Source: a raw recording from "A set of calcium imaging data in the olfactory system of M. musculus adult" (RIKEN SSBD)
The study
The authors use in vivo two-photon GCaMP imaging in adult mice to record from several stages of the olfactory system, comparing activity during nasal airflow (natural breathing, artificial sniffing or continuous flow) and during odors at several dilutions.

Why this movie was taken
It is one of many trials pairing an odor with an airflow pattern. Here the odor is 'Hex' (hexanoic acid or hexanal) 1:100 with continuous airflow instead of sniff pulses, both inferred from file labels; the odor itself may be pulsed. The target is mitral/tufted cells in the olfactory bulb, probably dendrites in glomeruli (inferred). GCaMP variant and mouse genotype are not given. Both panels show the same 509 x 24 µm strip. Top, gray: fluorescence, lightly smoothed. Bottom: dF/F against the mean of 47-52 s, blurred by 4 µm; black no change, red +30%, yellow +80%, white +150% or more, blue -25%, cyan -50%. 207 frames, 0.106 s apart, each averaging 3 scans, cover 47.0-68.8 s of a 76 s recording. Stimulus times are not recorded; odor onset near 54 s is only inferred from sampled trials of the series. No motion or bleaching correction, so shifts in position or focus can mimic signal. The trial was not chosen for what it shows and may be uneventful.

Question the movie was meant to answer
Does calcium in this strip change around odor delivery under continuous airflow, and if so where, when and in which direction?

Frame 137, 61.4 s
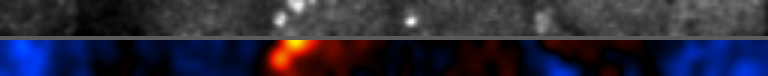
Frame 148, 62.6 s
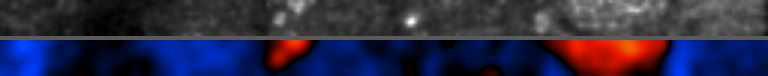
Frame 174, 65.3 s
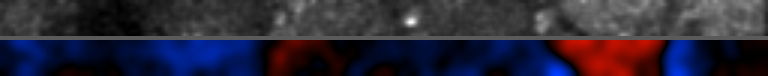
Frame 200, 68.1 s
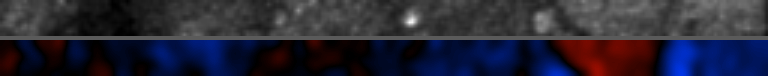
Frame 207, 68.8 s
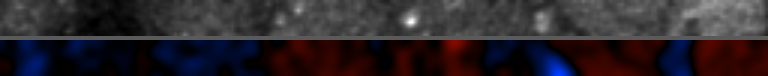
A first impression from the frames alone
One of two co-driven glomeruli drops below rest after the bursts, then becomes active alone for seconds. Seen: the two leading domains share ten bursts and both lie below baseline near 61.9 s. By 62.6 s this domain is up about 25% within its former borders while its partner stays silent. It holds as a low plateau for about 3 s and is still slightly raised near 68 s. Known: some juxtaglomerular neurons respond to odor offset. Inference: lingering odor alone should hold the signal up rather than let it empty first, so rebound from inhibition, true offset input or late odor return through the airflow are all open. Confidence is high that it is real, low on mechanism.

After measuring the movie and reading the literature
One glomerulus falls silent, then reactivates after odor
In three of three trials with one odor, a single spot in the mouse olfactory bulb (a probable glomerulus) dropped below its resting level after a train of odor-driven bursts and then, over a second after the last burst, switched back on for several seconds, while a neighbouring spot that shared the bursts stayed near or below rest.

The tests that would settle the cause (odor trace, varied odor duration, clean air, input imaging) cannot be run on these files. What follows is one domain, six trials, one field of view and probably one animal.

Seen: under the odor labelled Hex, two domains, probably glomeruli holding mitral/tufted dendrites, share ten bursts. Afterwards both fall below rest, as do others. About 1.5 s after the last burst peak one of them, F, climbs abruptly, then decays over several seconds; its partner stays near or below rest. The dip (4-frame mean -0.13) and the rebound (0.21 over 2 s) both lie far outside anything in the same windows before odor (-0.04 and 0.017). The sequence recurs in 3 of 3 Hex trials, two with continuous and one with periodic airflow, in both halves of the strip, at 1.16-1.80 s. A strip-wide scan finds it only in F. F is not strictly alone: small bright bodies near P stay raised throughout.

Could processing make it? Averaging three scans and a 4 um blur cannot create a second-long dip or a rise confined to one domain. Unsubtracted detector offset scales amplitudes but not signs. The landmark moves 0.15 native px or less and loses at most about 4% in the gap, so drift or dimming may trim the dip slightly but not produce it.

Controls are partial. The sequence is absent in 0 of 3 ethyl hexanoate trials' records, that is, it appears in none; but F is hardly driven there, so odor identity and prior drive are not separated. Counter to a clean split, F is slightly raised early after that odor too (0.034-0.134), without a dip. And because every train has ten bursts, offset locking is assumed, not shown.

Inferred: excitation unmasked as inhibition lapses. An emptying signal followed by an abrupt rise favours this over simple lingering odor. Against it, the suppressed left domain was still low when F rose, the delay varies, and F's dips between early bursts turned out to be within noise, so I withdraw them. Residual odor on a sensitive glomerulus is the main rival: the decay of 1.6-1.9 s resembles washout and inhibition-limited glomeruli are common. A late puff seen only by F is not excluded.

Known: PMC13066794 reports seconds-long post-odor activity in mouse mitral/tufted glomeruli, generally opposite to the odor response, and mentions ON-to-OFF-activation transitions. What is left is a resolved example against the general rule: a strongly driven domain that dips and returns beside a co-driven one that does not. The source figures could not be checked.

Next: image sensory axon calcium or glutamate in F with an odor trace, varying odor duration and dilution.

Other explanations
1. Residual odor on a sensitive glomerulus, masked at first (0.30; overlaps with the best explanation but needs continuing input). For: decay tau 1.85 and 1.64 s in the continuous trials resembles washout (no usable fit in Hex_8); inhibition-limited glomeruli are common. Against: washout alone should not empty first, and the rise is abrupt.
2. Late odor return or second puff (0.10). For: would be abrupt; 3 trials could share a tubing fault. Against: A, P, C and R show no matching rise; delay varies by 0.64 s. A faint puff seen only by F is not excluded.
3. Sensory-neuron rebound (0.07). Not testable here; no axon imaging.
4. Motion, focus, bleaching or blood absorption (under 0.03 for the rebound; they may add a little to the dip). Centroid of a bright landmark moves 0.15 native px or less (about 0.1 um) between pre-odor, gap and rebound in the main movie; its intensity is 0.96-0.99 of rest in the gap in the Hex trials, so a general loss of a few per cent cannot make dips of 12-22%. The landmark picks up neuropil light, so this is an upper-bound estimate only.
5. Spontaneous event or mechanical airflow response (under 0.03): 3/3 at similar delays under two airflow modes, but with no clean-air control.

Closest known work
Nearest: PMC13066794 (opened). Mouse mitral/tufted dendrite GCaMP6f in glomeruli; post-odor activity for seconds, suppression of ON glomeruli, rebound of suppressed ones; release of inhibition proposed. Differs: its population rule is ON/OFF anticorrelation; here a strongly ON domain is the one that returns, after a dip. It mentions a 'transition from ON excitation to OFF activation', so the kind is covered. Left as new: a resolved burst-dip-rebound sequence in one domain beside a co-driven one that stays down.
PMC3578271 (opened): juxtaglomerular OFF cells; rebound firing in 4/7 odor-inhibited neurons. Single interneurons, not a burst-driven glomerulus.
PMC11908152 (opened): inhibition-limited sensitive glomeruli; supports rival 1; no 'offset' or 'rebound' match.
PMC6397952 (opened): mitral/tufted spikes to concentration decrements; no such gap in passages read.
PMC8059884 (opened): glutamate input with slow decays and biphasic responses; no delayed rebound in passages read.
PMC3610170 (opened): awake offset responses from sniff bursts; breathing is not recorded here.
PMC7073388, PMC5890244 (opened): nothing comparable in passages found.

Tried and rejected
- Gray-panel amplitudes (+0.5 to +0.6): inflated by display black level; replaced by decoded dF/F.
- Dips of F between early bursts as a sign of inhibition: withdrawn, within pre-odor frame noise or rhythm.
- 'Odor identity decides' and 'offset-locked': withdrawn, since F is not driven by the other odor and train length never varies.
- Strip-wide release of inhibition: L still low in the main movie.
- Continuing 0.6 s pulses inside the rebound: 1.48 Hz in main, 1.96 Hz in Hex_6, so no repeat; 1.68 Hz in Hex_8 is the pre-odor rhythm.
- Automatic timing of the ethyl hexanoate bump picked later noise; fixed windows with a pre-odor null used.
- Decay fit in Hex_8 unusable (tau 17 s).

